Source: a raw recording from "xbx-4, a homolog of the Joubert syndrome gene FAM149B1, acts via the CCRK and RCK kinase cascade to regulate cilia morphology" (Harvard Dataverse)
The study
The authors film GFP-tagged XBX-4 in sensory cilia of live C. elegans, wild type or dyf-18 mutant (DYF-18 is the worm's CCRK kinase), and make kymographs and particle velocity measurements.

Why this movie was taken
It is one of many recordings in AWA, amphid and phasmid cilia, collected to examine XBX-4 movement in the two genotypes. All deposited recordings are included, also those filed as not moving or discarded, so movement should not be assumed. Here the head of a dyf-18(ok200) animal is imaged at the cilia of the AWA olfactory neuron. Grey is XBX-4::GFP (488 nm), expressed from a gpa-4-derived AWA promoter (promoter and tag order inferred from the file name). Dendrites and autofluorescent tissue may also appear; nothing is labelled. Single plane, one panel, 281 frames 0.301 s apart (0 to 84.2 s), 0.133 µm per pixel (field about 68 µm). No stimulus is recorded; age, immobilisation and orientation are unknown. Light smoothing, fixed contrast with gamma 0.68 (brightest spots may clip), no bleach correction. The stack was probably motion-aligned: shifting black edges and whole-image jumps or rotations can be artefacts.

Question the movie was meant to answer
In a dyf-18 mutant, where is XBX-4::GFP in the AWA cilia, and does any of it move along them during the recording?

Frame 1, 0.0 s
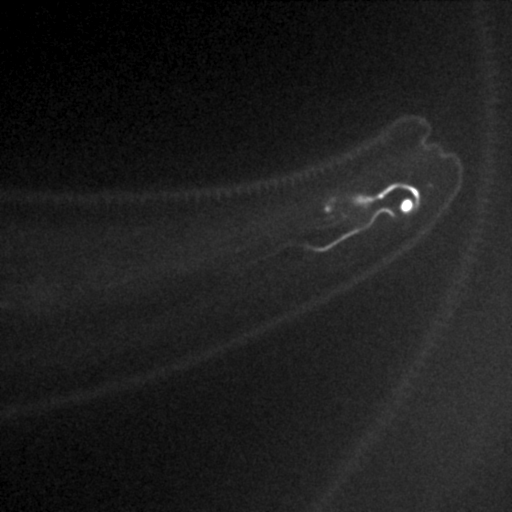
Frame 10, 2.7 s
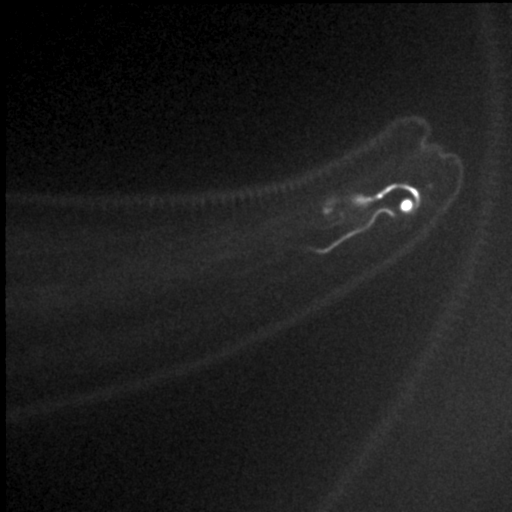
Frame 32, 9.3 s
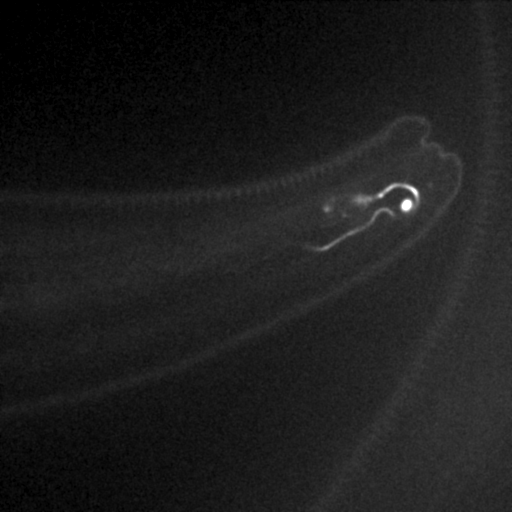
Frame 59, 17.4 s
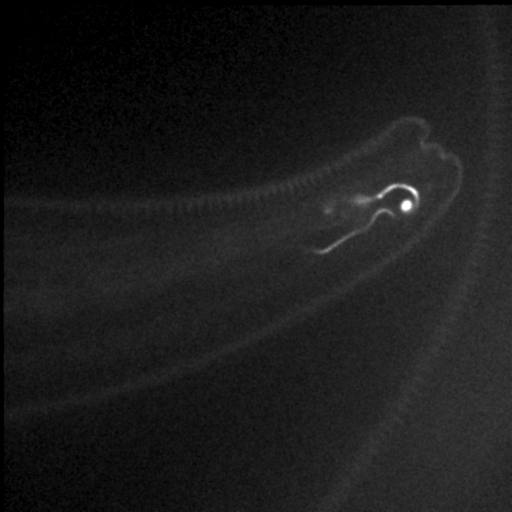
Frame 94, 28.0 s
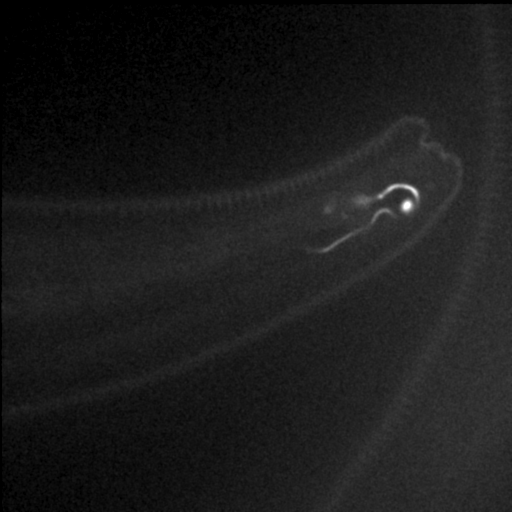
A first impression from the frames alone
XBX-4 trains run at about 1.5 µm/s on one process and 0.6–0.7 µm/s on the other, in the same animal. The notes measure a stable, roughly twofold speed difference. Projection can only lower an apparent speed, so 1.5 µm/s is a floor for those tracks, apart from tissue drift, and it already lies above the 1.2–1.3 µm/s quoted for anterograde cargo in distal segments of other worm cilia. From other work, loss of DYF-5 lets kinesin-II into distal segments, and DYF-18 is thought to act in the same pathway. One might therefore expect slower distal trains here, not fast ones. Possible readings are OSM-3 acting without kinesin-II drag, fast dynein-driven retrograde transport, or arc speeds lowered by tilt. The arc lies partly out of plane, so foreshortening may explain part of the gap.

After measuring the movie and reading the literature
Cilium cargo runs at two different speeds
In one mutant worm, a cilium protein travels at about 1.5 micrometres per second along one thin process and at about 0.65 rising to about 0.9 along a brighter one; both speeds are close to those known from other worm cilia, and why they differ here was not tested.

What could not be tested comes first: whether the two processes are one cilium, how wild-type speed varies with position, which motors act, and true path length in depth.

In this one dyf-18 animal a bright arc leaves a swelling, curves to a very bright round spot, and beside the spot a thinner process hooks and runs toward the tail. XBX-4 moves at different speeds on the two. On the dim process it flows away from the hook at 1.4-1.7 µm/s in 16 of 16 window-by-period tests. On the arc it flows outward at about 0.65 µm/s. Injected trains were recovered within 0.02 µm/s, and end drift is about a hundred times too slow to matter. The first reader missed that arc trains speed up, to about 0.9-1.0 µm/s in the far part, so the twofold gap is partly a gradient.

Some measurements are weaker. Short blocks scatter, up to 3.8 µm/s in the faint middle of the dim process; single-train fits on the arc are broad; one late arc test over the near half fell below the null, and a few reverse scores slightly passed it.

Could the imaging have produced this? It is a single plane, so tilt lowers apparent speed. Making 1.47 look like 0.67 needs 63°, yet the arc is evenly sharp early on. Some tilt exists, and it may explain part of the gap. Smoothing and motion alignment would not create steady trains over micrometres, and scrambled data do not.

Both speeds resemble known ones. Wild-type dynein subunits travel at 0.75-0.79 then 1.19-1.30 µm/s. The averaged 1.47 is about one particle SD above the distal value; trains near the kink, 1.72, are about two. This is modest evidence against slowed outer trains here, and says nothing of cause.

The other movies divide. Two of three other dyf-18 movies contain both a slow and a fast stretch. Only one, 026, rises outward to 1.1 µm/s or more on one trace, and noisily; 012 has the reverse order and 005 stays at 0.70-0.85 over 18 µm. Wild type gave no speed map; two traces in 066 did exceed the null, at 0.35-0.48 µm/s, and were not verified. Nothing here links the pattern to dyf-18.

I favour ordinary slow-then-fast IFT at about 50%, with separate cilia the main rival. Continuity tests were inconclusive or below threshold, and AWA is said to lack clearly demarcated segments. The deposit already includes velocities, and I could not read the paper. I score it a real case of a known kind.

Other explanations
1. Separate cilia or branches (left and right AWA) with different motor mixes: about 25%. For: no resolved link; speeds differ between processes and animals (005 flat, 012). Against: the arc itself accelerates.
2. Foreshortening of the arc explains the whole gap: about 12%. For: base and apex are at somewhat different depths, and no Z-stack exists. Against: 63° needed while the arc is evenly sharp; similar rise in 026, which also lacks depth correction.
3. Dynein-driven retrograde flow, or dendritic transport, on the dim process: about 10%. For: it runs toward the tail with a faint extension. Against: no opposite stream clearly above the null; published retrograde speeds are 1.1-1.35, no closer to 1.47; cilia in 005 and 026 also fold back with outward flow.
4. Drift, alignment or method artefact: about 3%. Against: scrambled nulls and injected trains.

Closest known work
Nearest opened: PMC3112216 (passages). Same: slow then fast anterograde transport, 0.75-0.79 then 1.19-1.30 µm/s. Differs: dynein subunits, wild type, segments identified. Left as new: only the speeds of XBX-4 by process in one dyf-18 AWA recording, if the source paper does not already give them.
PMC9391949 (passages): same allele and neuron; AWA lacks clearly demarcated segments; morphology, no velocities in the passages read.
PMC11593760 (passages): AWA IFT analysed only in the proximal stalk.
PMC11043347 (passages): motor speed increases from the base in chemosensory cilia; different labels.
PMC3555962 (opened): OSM-3 alone enters distal segments, faster.
PMC3555793 (opened): DYF-5 homologues and IFT speed in mammalian cells.
PMC11217292, PMC12158429 (passages): DYF-5/DYF-18 and OSM-3; no matching measurement. The latter cites Burghoorn 2007, whose title says DYF-5 loss reduces kinesin-2 speed; not read. 
PMC13126320 (passages): xbx-4 behaviour.
Not available: PMC12020746, PMC2063699, PMC1855366.

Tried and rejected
Arc-to-hook lag correlation: unstable across blocks; the arc control failed in most blocks, and the short-block p values rest on few distinct shifts. Kymograph through the bright spot: uninformative, clipped. Cuticle registration: whole-pixel only, up to about 3 px. Wild-type traces: no speed map; two in 066 exceeded the null, unverified. 026 at 8-10.5 µm gave 3.47 and 3.16 in two of four blocks, so its rise is noisy there. 005 gave 0.33 and 1.18 in two inner windows before settling at 0.70-0.85. Other 026 traces gave 0.93-2.39 and noise beyond about 5 µm.

